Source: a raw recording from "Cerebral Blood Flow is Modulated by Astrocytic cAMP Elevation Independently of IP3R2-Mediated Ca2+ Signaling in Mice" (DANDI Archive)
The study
The authors ask whether raising cAMP in mouse cortical astrocytes changes vessel diameter, and whether this needs calcium release through the IP3 receptor type 2 (IP3R2). bPAC, a bacterial enzyme that makes cAMP under blue light, is expressed in astrocytes by AAV.

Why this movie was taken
It is one of many similar recordings, in IP3R2 wild-type and knockout mice, that follow astrocyte calcium around a blue-light pulse; startle sessions serve as comparison. Here: awake wild-type male, 20 weeks, somatosensory cortex from above, one-photon macroscope. Left: fluorescence of a red astrocytic calcium indicator (brighter when calcium rises); vessels are dark, single cells not resolved. Right: smoothed brightness change from the first 14 s, black -20% to white +20%, mid-grey none. Blue light 14.2 to 15.2 s; the even flash then is light leaking into the camera. Raw frames 255-704 of 1600 at 5 Hz, 3 averaged per frame (0.6 s), 0 to 89.4 s. Motion and bleaching are not corrected; blood volume, movement and bleaching also alter brightness. Spatial scale not recorded; the picture may be rotated or mirrored.

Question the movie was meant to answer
Does astrocyte calcium fluorescence in wild-type cortex change after the blue-light pulse, and if so in which direction, when and where?

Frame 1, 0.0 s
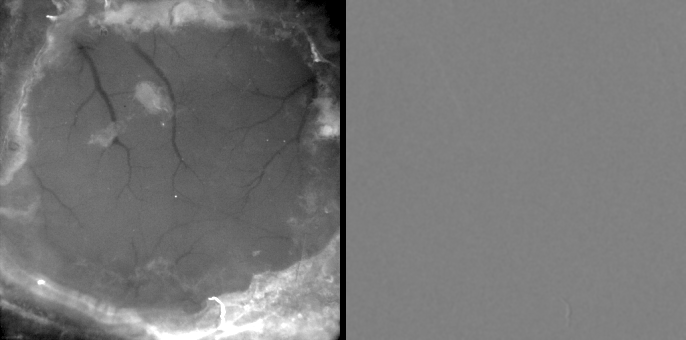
The astrocytes of an awake mouse's somatosensory cortex form a continuous sheet here, seen through a cranial window, with surface vessels branching over it. Their red indicator supplies the diffuse glow across the tissue, and blood absorbs light, so the vessels stand out dark. Two brighter patches beside the large vessels could be denser expression, scarring at virus injection sites or autofluorescent tissue; the bright rim is probably bone, dura or cement.

From other work, astrocytes wrap vessels with endfeet and raise calcium largely when Gq-coupled receptors, such as those for noradrenaline released in arousal, drive IP3 production and IP3R2 opens the endoplasmic reticulum store. cAMP is made by a Gs-linked pathway, but the two meet at the store: in other cells cAMP and its kinase PKA make IP3R2 respond more strongly to IP3 [PMC5471599]. bPAC lets blue light make cAMP directly inside astrocytes, so the experiment asks whether that alone shifts calcium, up or down, in animals whose IP3R2 is intact.

The pulse is still 14 s away and the cortex is at rest: the change map is almost uniformly mid-grey, so no region departs visibly from its own pre-pulse average. The summed signal shows no large coordinated calcium event, though small events in single astrocytes would be averaged away. The faint curved edge in the map matches a bright structure on the rim, and so is probably slight movement.

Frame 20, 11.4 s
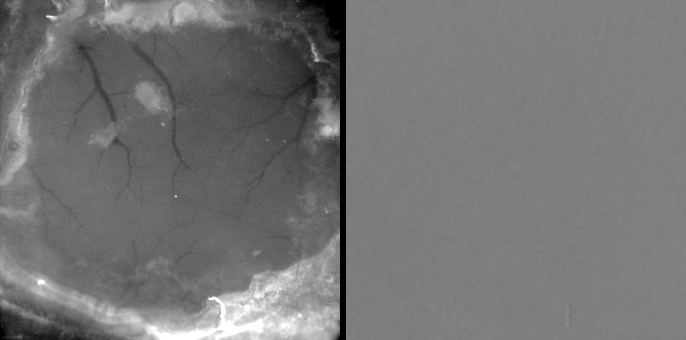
The astrocytes' sheet is quiet but not flat before the pulse. Its signal swells by about 1 to 1.6% between 2.4 and 3.6 s, most on one side of the window, then dips by just under 1% near 8.4 to 9.0 s. The rim moves with it at up to about half the size, and no patch or wave spreads, so this is a broad fluctuation, not a clear calcium event. It sets the scale that a response to cAMP must exceed.

The large surface vessels fluctuate too, and lead the tissue. All of the visible trees turn brighter relative to the tissue near 1.8 s, darker near 5.4 to 6.0 s, and return to mid-grey by 7.2 s; the tissue peaks and dips one to three seconds later. Blood absorbs light, so the simplest physiological reading is a swing in the blood that the large vessels and then the capillaries hold, as vessels of awake mice dilate and constrict with arousal and movement. A small change of focus could contribute. Neither requires astrocyte calcium to change, so similar signals after the pulse would not by themselves show a response to cAMP.

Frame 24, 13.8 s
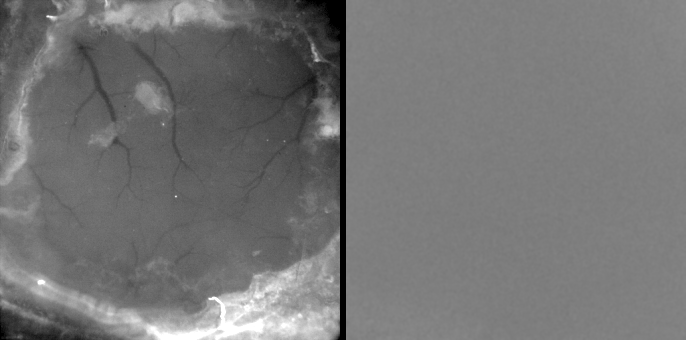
The astrocytes reach the blue-light pulse without any visible coordinated calcium event. Between 11.4 and 13.8 s the tissue between the vessels stays within half a per cent of its pre-pulse average, the large vessels show no further swing, and the edge at the rim has faded, so the brain is also fairly still. The barely lighter tint toward one side of the window in the last frames is no larger than earlier flicker and extends across the non-cortical rim, so it gives no evidence of a calcium rise.

The baseline is not perfectly level: beneath the flicker the cortex has slipped by roughly half a per cent over the 14 s. Bleaching could do that, and a slow effect of bPAC, which has some activity in the dark in other work [PMC8522238], is not excluded; a steady effect on resting calcium would be invisible because the map shows only change. A later change of several per cent across the tissue would stand out from this baseline, but a slow drift would be hard to separate from it, as well as from light leak and blood volume.

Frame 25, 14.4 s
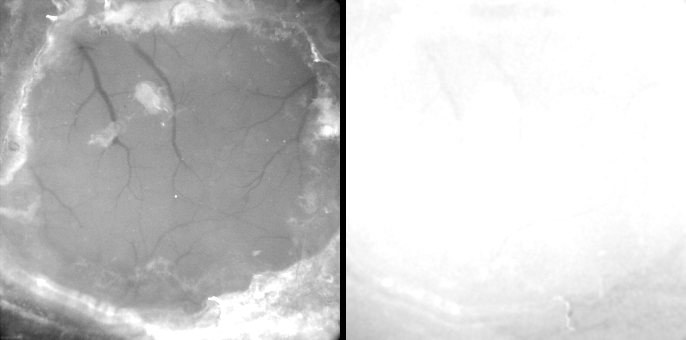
The blue light is now on, so bPAC in the astrocytes is presumably converting ATP to cAMP, but neither cAMP nor any calcium response can be read at this moment. The cortex jumps by about 20%, to or past the limit of the map, within one 0.6 s step, and the non-cortical rim brightens too, by some 11 to 19%. Astrocyte calcium could not do that outside the brain, so light leaking into the camera accounts for the jump, and a true change of either sign could be hidden beneath it.

The vessels gain less light than the tissue around them, and a fine branch far from the large vessels becomes easier to see. Haemoglobin absorbs blue light strongly, so blood probably removes part of the added light. The vessel outlines in the map therefore do not show dilation, constriction or an endfoot calcium signal. Only what remains after the light goes off can test the astrocytes' response.

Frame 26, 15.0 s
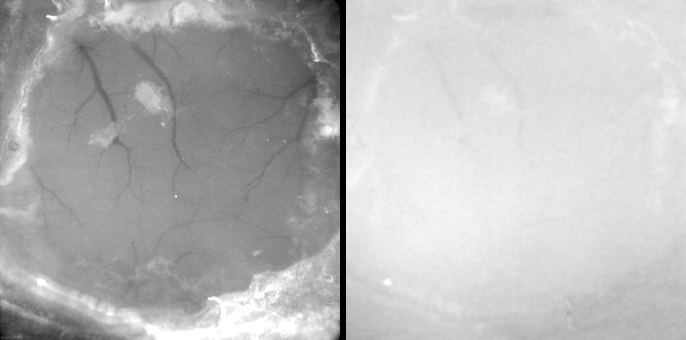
The blue light is ending, so astrocyte bPAC has probably had almost its full pulse, but this interval still cannot show a calcium response. Brightness falls from beyond the map's limit to a gain still near its upper end within one 0.6 s step, across both cortex and non-cortical rim. Astrocyte calcium would not fall in step with tissue outside the brain. The pulse ends at about 15.2 s, so this averaged frame probably mixes lit and unlit exposures, and the remaining gain is mostly leak.

With the map no longer saturated, the bright patch beside the large vessel and several rim structures gain more than their surroundings. Because bone or dura does the same, blue-excited autofluorescence or scatter is likelier than local calcium. The large vessels still gain least, as expected from absorption by blood.

In other work bPAC stays active for seconds after light ends, so cAMP may still be building up.

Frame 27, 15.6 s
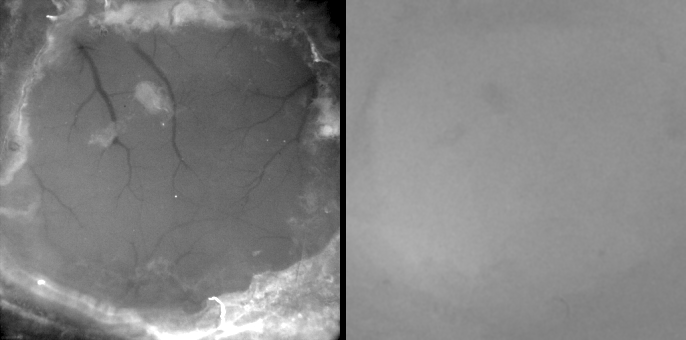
The blue light is off, so the astrocytes can be read again. Their indicator sits above its pre-pulse average across the cortex, by about 2 to 4% over most of it and 6 to 7% on the strongest side of the window. The abrupt drop from the previous frame is the end of the leak, not a fall in calcium.

The excess is broad and weaker over much of the rim, so it follows the tissue better than the flash did, although within the cortex it is largest where the flash was also brightest. The two bright patches, one of which gained extra light during the pulse, now gain less than their surroundings, as expected if much of their glow is not calcium-sensitive.

This could be the start of an astrocyte calcium rise driven by cAMP, but some red indicators brighten briefly after blue light without any calcium change. In one such indicator that effect halves in under a second [PMC3586699], whereas a calcium response could hold or keep growing. The large vessels do not stand out in the map, so a blood volume swing is not an obvious cause.

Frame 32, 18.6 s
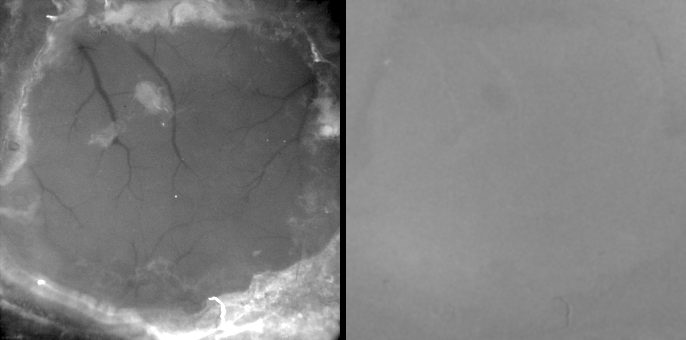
The astrocytes' excess fades over these 3 s instead of growing, but slowly at first. It loses only about a quarter to a third by 18.0 s, then drops faster, and by 18.6 s about half remains: nearly 4% on the strongest side and under 2% elsewhere. Photoactivation with the sub-second half-life measured in R-GECO1 [PMC3586699] would be almost gone by now. The indicator here is not named, and a slower optical after-effect could look similar, but a modest, broad calcium rise that is already ending has become the likelier reading. It does not spread.

The two large vessels and the tree on the opposite side turn slightly brighter than the tissue from 16.2 s, by about half a per cent at most, near 17.4 s. The vessels remain faintly bright at 18.6 s. Yet the large vessel nearer the strong side is not narrower. Its outline is already about 3% wider than before the pulse, close to the limit of what can be measured. Simple constriction is therefore unlikely for this vessel. Better oxygenated blood, which absorbs less red light, or a slight change of focus could brighten it. The swing is no larger than before the pulse, and it is not evidence for endfoot calcium.

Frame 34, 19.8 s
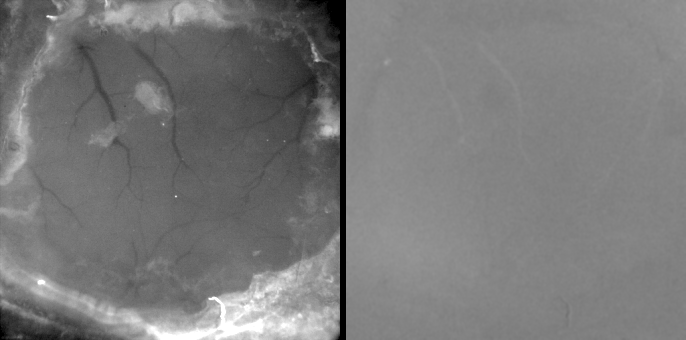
The astrocytes' indicator signal keeps settling toward its pre-pulse average, about 4.6 s after the light ended. Between 18.6 and 19.2 s the tissue and part of the rim drop by roughly a further 1%, leaving about 0.5% over most of the cortex and 2.5% on the side where the excess was strongest. The bright patch beside the large vessel, which had lagged behind its surroundings, now nearly blends in, as expected if the surrounding excess is disappearing. A remainder this long after the light is hard to explain by sub-second photoactivation and fits better with a small calcium rise that is ending, though flicker common to cortex and rim shapes the decline. No delayed second rise has appeared.

The large vessels and the tree on the opposite side stay brighter than the tissue throughout: they soften near 19.2 s and strengthen again by 19.8 s, as parts of one swing that began at 16.2 s. All the trees change together, so a shared change in blood oxygenation or content, or in focus, is likelier than local constriction, and the large vessel nearer the strong side remains a few per cent wider, not narrower.

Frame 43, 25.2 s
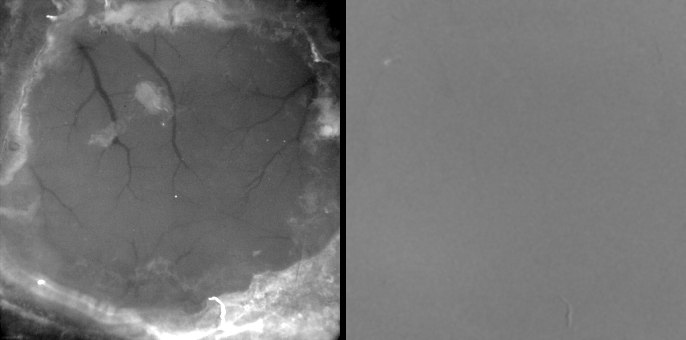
The astrocytes' indicator signal has now returned to its pre-pulse average over most of the cortex, about 10 s after the light ended. Most of it crosses the baseline near 21 s, but the side where the excess was strongest stays 1 to 2% above until 24.6 s and about 0.5% above at 25.2 s, when the whole field dips slightly. The early excess was therefore transient, outlasting its first seconds only where it began strongest, which favours a weak calcium rise over fast photoactivation without proving it. No second rise or wave has followed, and there is no clear fall below baseline. Because cAMP can outlast the light, a slower effect remains possible.

The vessels lose their brightening between 20.4 and 21.0 s and stay nearly invisible in the map afterwards. The large vessel nearer the strong side, however, keeps an outline about 4 to 5% wider than before the pulse, with faint darkening along its edges. This would be a small dilation, probably too slight to see by eye. The other large vessel does not clearly share it, so a general loss of focus explains it less well. The edge at the rim is visible again at 25.2 s, so slight movement continues.

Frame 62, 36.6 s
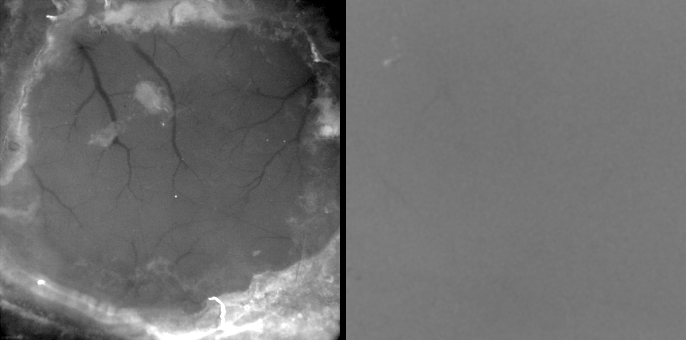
The astrocytes show no large second calcium response up to 21 s after the light ended. The tissue brightens unevenly between 25.8 and 28 s, by about 2% on the side that held the early excess and hardly at all opposite. It then dips by 30.6 s to about 1 to 1.5% below its pre-pulse average over most of the cortex. It recovers partly near 34 s and lies about 1 to 1.5% low again at 36.6 s. The strong side stays higher than the rest for most of this time, so a trace of the early response may persist beneath a slow decline. Bleaching, more blood or a small fall in calcium could cause that decline.

The brain moves near 26.4 s, when paired light and dark edges appear along the rim. All the vessel trees brighten with it from 25.8 to 29.4 s, resembling the earlier swing without a flash, which weakens any link between that swing and the light. The large vessel nearer the strong side and its branches then darken clearly at 30.6 s, as the tissue dips, so both probably fill with blood. Fine branches darken again at 36.6 s. The same vessel's outline remains about 3 to 5% wider than before the pulse, with both edges darker, which suggests a small dilation outlasting the swings.

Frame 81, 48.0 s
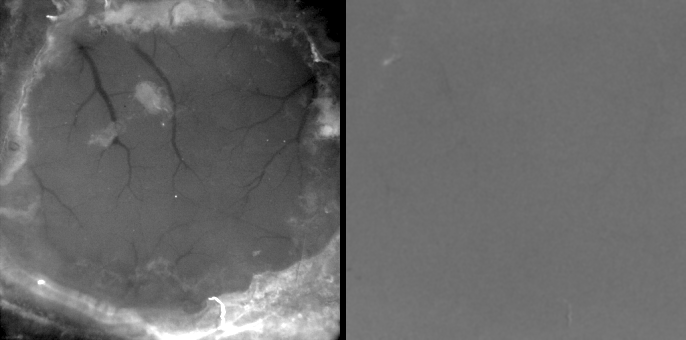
The astrocytes' indicator signal continues the broad decline that began near 30 s, now about 33 s after the light ended. It reaches about 2% below its pre-pulse average by 39.6 s, hovers there, rebounds to nearly baseline on the strong side at 45.6 s, and touches nearly 3% below at 48.0 s, with no front or focus. The strong side keeps a slight lead over the rest until about 45 s, then loses it.

A cAMP-driven fall in astrocyte calcium could be this slow and widespread. However, unlike the early excess, the decline is nearly as deep over part of the non-cortical rim as over cortex, which favours bleaching, illumination or focus, although scattered cortical light could reach the rim. The pre-pulse signal was already slipping at a similar rate, so slow bleaching may account for part of it.

The large vessel nearer the strong side darkens again at 39.0 s and intermittently after that. Its outline, and its side branch, stay a few per cent wider than before the pulse, with both edges darker, as if it holds more blood. Fine branches elsewhere are also slightly dark on average. A small dilation lasting tens of seconds is the simplest reading, but one recording cannot tie it to cAMP.

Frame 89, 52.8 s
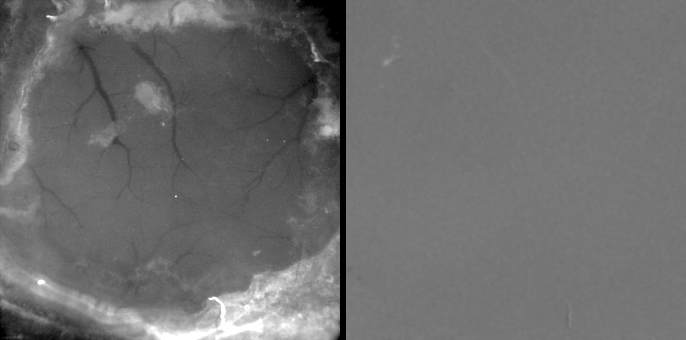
The astrocytes' indicator signal stays below its pre-pulse average, but the fall does not deepen. It eases to about 1.5% by 49.8 s, dips again to nearly 3% by 51.0 to 51.6 s and recovers to about 1.5% at 52.8 s, about 38 s after the light ended. These swings take only a second or two and move the tissue and much of the rim together, so illumination, focus or blood volume explains them more easily than a coordinated calcium change. The deepest point at 48.0 s was therefore partly flicker. A small sustained fall in calcium after cAMP remains possible beneath it, but has no distinct focus or front.

One large vessel and its branches darken relative to the tissue at 50.4 s, remain dark at 51.0 s and fade by 52.2 s. A brief gain in blood would do this, as would a focus shift. A faint bright line then follows the neighbouring large vessel. Beneath the swing, the outline of the vessel that darkened remains a few per cent wider than before the pulse, so a small lasting dilation of this one vessel is still possible; its neighbour shows none.

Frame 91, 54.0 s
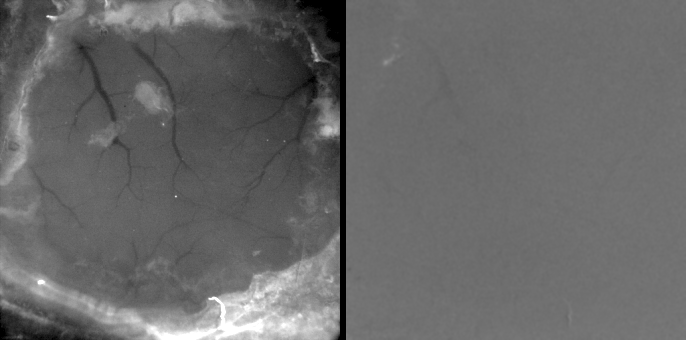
The astrocytes' indicator signal dips a little further below its pre-pulse average, about 39 s after the light ended, but the step is no larger than the earlier flicker. It takes 1.2 s and covers cortex and much of the rim without a focus or front, so it adds no clear evidence of a calcium fall driven by cAMP.

The vessels change with it. One large vessel and its side branch darken faintly from 53.4 s and more clearly by 54.0 s, with weaker traces along fine vessels elsewhere in the window. The same large vessel darkened during the dip near 50.4 s. A brief gain in blood would darken the vessels and, through the capillaries, the tissue between them. Blood alone explains the dimmer rim less well, so focus or illumination may contribute. No obvious bright line flanks the dark vessel, making a purely sideways shift less likely. Whether the darkening lasts will show if this is more than another short swing.

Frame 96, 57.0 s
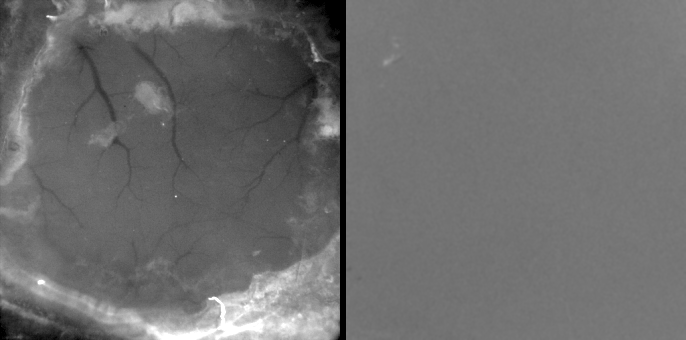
The astrocytes' indicator signal climbs back toward its pre-pulse average over these 3 s, from nearly 3% to just under 2% below it, about 42 s after the light ended. The recovery is shallow and uneven, covers cortex and much of the rim together, and has no focus or front. The dip at 54.0 s was therefore another short swing, not a deepening calcium fall. The partial recovery also argues against irreversible bleaching as the only cause of the dimming, but cannot separate a small reversible calcium fall from changes in blood, focus or illumination.

The large vessel and its side branch lose most of their darkening by 54.6 s and are almost invisible in the map by 55.8 s, apart from a faint trace at 56.4 s. So brief a change fits a passing gain in blood or a focus shift, and is separate from the slight widening of the same vessel, which is still present at about 3% near 56 s. The vessels clear before the tissue finishes brightening, so blood in the large vessels alone does not explain the tissue signal. A small spot on the rim near this vessel is now about 2.5% brighter than its surroundings with no matching dark edge, so it is a local change outside the cortex and not displacement of the brain.

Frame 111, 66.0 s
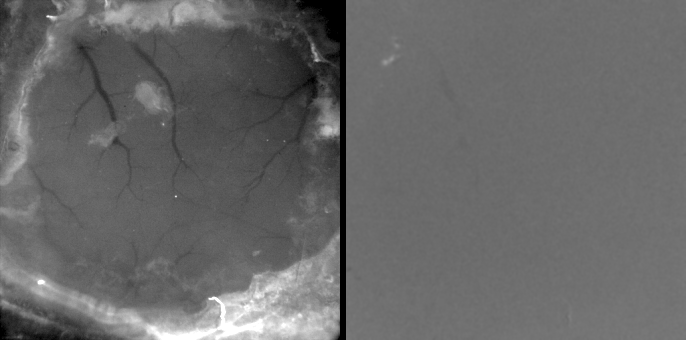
The astrocytes' indicator signal remains below its pre-pulse average, about 51 s after the light ended. It loses most of the recovery within a second of 57.0 s, then wavers between about 2 and 3% below, touching 3.1% at 66.0 s, again across cortex and rim without a focus or front. The offset that built up after 30 s thus persists beneath the flicker, but has levelled off. A small sustained calcium fall after cAMP could contribute, yet the dimming is about as deep over one part of the rim as over the cortex. In an unpulsed session of the same mouse, cortex and rim dim together by about 1% over a similar stretch, so bleaching probably supplies part, with illumination, focus or more blood in the tissue adding the rest.

Faint bright lines follow all the vessel trees at 59.4 to 60.6 s, mostly gone by 61.8 s. One large vessel then darkens at 65.4 to 66.0 s as the tissue dims, repeating the pairing seen near 50 and 54 s. Recurrent small gains in blood, as in spontaneous vasomotion, would explain it, but focus shifts remain possible. The outline of this vessel has meanwhile narrowed from about 3% to only 1 to 2% wider than before the pulse, so its small dilation is subsiding.

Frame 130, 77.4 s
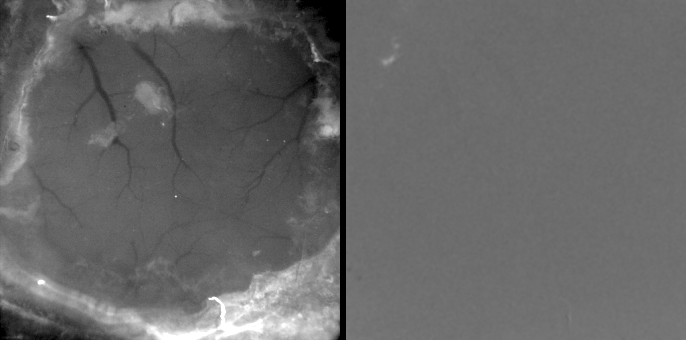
The astrocytes' indicator signal stays 2 to 3% below its pre-pulse average, now about 62 s after the light ended. It rocks up and down about every two to two and a half seconds, easing to about 2% at 71.4 s, dipping to about 3.3% at 72.6 s and standing near 3% at 77.4 s, in cortex and rim together and without a focus or front. The offset has therefore lasted well over half a minute without recovering or progressing. A small lasting calcium fall driven by cAMP would look like this, but the change still covers cortex and much of the rim, so bleaching, illumination or focus remain at least as likely. So regular a rhythm suggests breathing, movement or blood rather than calcium. No delayed calcium rise or wave has appeared.

The large vessel that darkened at 66.0 s blends into the tissue by 66.6 s, so that too was a passing gain in blood or a focus shift. The tissue dims at 77.4 s with barely any vessel trace, so large-vessel blood alone cannot explain the tissue signal. The small rim spot keeps brightening slowly without a dark partner edge, a local change outside the cortex.

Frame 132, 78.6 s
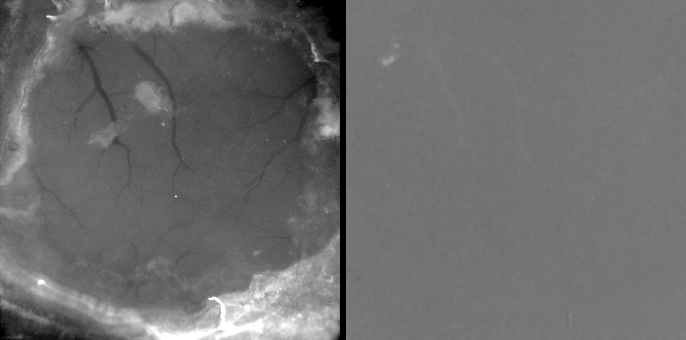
The astrocytes' indicator signal recovers by about 1% but stays about 2% below its pre-pulse average, about 63 s after the light ended. Most of the step falls between 78.0 and 78.6 s and lifts cortex and rim together, without a focus or front, so it is no larger than earlier flicker and does not indicate a delayed calcium rise. It does show again that part of the dimming is reversible, which irreversible bleaching alone cannot explain.

The large vessels, almost invisible in the map at 77.4 and 78.0 s, turn faintly brighter than the tissue at 78.6 s, with weaker traces of the vessel tree on the opposite side. A brief loss of blood, as in spontaneous constriction, would brighten the vessels and, through the capillaries, the tissue between them; better oxygenated blood could do the same. The rim brightens too, so a focus or illumination change remains equally possible. One frame establishes neither constriction nor an endfoot calcium signal.

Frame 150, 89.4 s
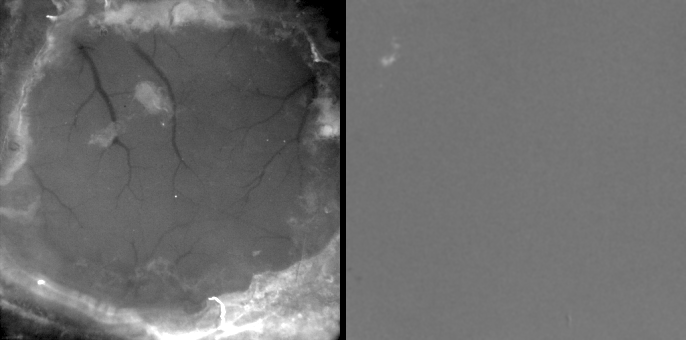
The astrocytes' indicator signal ends about 2% below its pre-pulse average, about 74 s after the light ended, with no delayed calcium rise, focus or wave. It dims to 3% at 84.0 s, recovers to about 1% at 85.8 s and dims again by 87.6 s, moving cortex and rim together, so these swings add no evidence of a calcium change.

The vessels alternate too. One large vessel is faintly dark at 84.0 s, both and the opposite tree brighten at 85.2 to 85.8 s, the other darkens slightly at 87.6 s, and all blend in by 89.4 s. Spontaneous changes in blood would do this, as would focus shifts. The vessel whose outline had been a few per cent wider is back at its pre-pulse width.

Overall, this wild-type recording shows an excess of 2 to 7% just after the pulse, which fades over several seconds and most slowly where it was strongest, then a shallow offset below baseline from about 30 s that levels off near 50 s. The first outlasts the photoactivation known from one red indicator and is probably in part astrocyte calcium. The second could include a cAMP-driven calcium fall, but bleaching, illumination, focus and blood remain unresolved; mice with the indicator but no bPAC would separate these.

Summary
Astrocytes form a sheet around cortical vessels and signal partly through calcium. Here bPAC should let blue light raise their cAMP directly, but cAMP itself is not measured. Before the pulse, the tissue fluctuated by 1 to 1.6% (2.4 to 9.0 s), following swings of the large vessels. Light leak hid the astrocytes at 14.4 and 15.0 s. At 15.6 s their indicator sat 2 to 4% above baseline, and 6 to 7% on one side. About half of this excess remained at 18.6 s; most of the cortex reached baseline near 21 s, while the strong side kept a lead until about 45 s. From about 30 s the signal slid below baseline, levelled off 2 to 3% down by about 50 s, and ended about 2% down at 89.4 s, with flicker shared by cortex and rim. One large vessel looked about 4% wider from about 17 to 56 s. No calcium wave or focus appeared.

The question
The movie answers this partly. Fluorescence rises after the pulse, broadly and most on one side of the cortex, then fades over several seconds; a shallow offset below baseline follows from about 30 s. The rise is probably partly astrocyte calcium. It is much weaker on most of the rim and outlasts the sub-second photoactivation of R-GECO1 [PMC3586699]. In another pulse recording of this mouse, two of other wild types and one of a knockout, the signal kept growing for about a second after the light, peaking at about 19%, 11%, 21% and 7%. No recording without bPAC was available, so an optical after-effect is not excluded. The offset is about as deep over part of the rim as over cortex, so bleaching, illumination, focus or blood could produce it. An unpulsed session of this mouse dims about 1% over a similar stretch. A small calcium fall and events in single cells cannot be excluded, and one knockout cannot settle the role of IP3R2.

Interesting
1. One large vessel widened by about 4%, both edges darkening, from soon after the pulse until about 56 s. This could be dilation driven by astrocyte cAMP or spontaneous dilation; confidence in the widening is moderate and in its cause low, because the other large vessel did not clearly share it and the other pulse in this mouse gave 2% at most. Labelled plasma and repeated pulses would test it.

2. The vessel trees brighten and darken together for seconds, before the pulse (1.8 and 6.0 s) and long after (30.6, 66.0, 85.8 s). This could be spontaneous changes in blood volume or oxygenation tied to arousal; confidence is moderate, because focus shifts look similar. A calcium-insensitive reference and pupil or locomotion tracking would test it.

3. The early excess was uneven, largest where the flash was also brightest, and weak in the two bright patches. Uneven blue light, or indicator or bPAC expression, could cause this, as could scarred or autofluorescent tissue in the patches; confidence in any one cause is low. Mapping illumination and expression, staining for GFAP, and repeating the pulse in mice with the indicator but no bPAC would separate them.

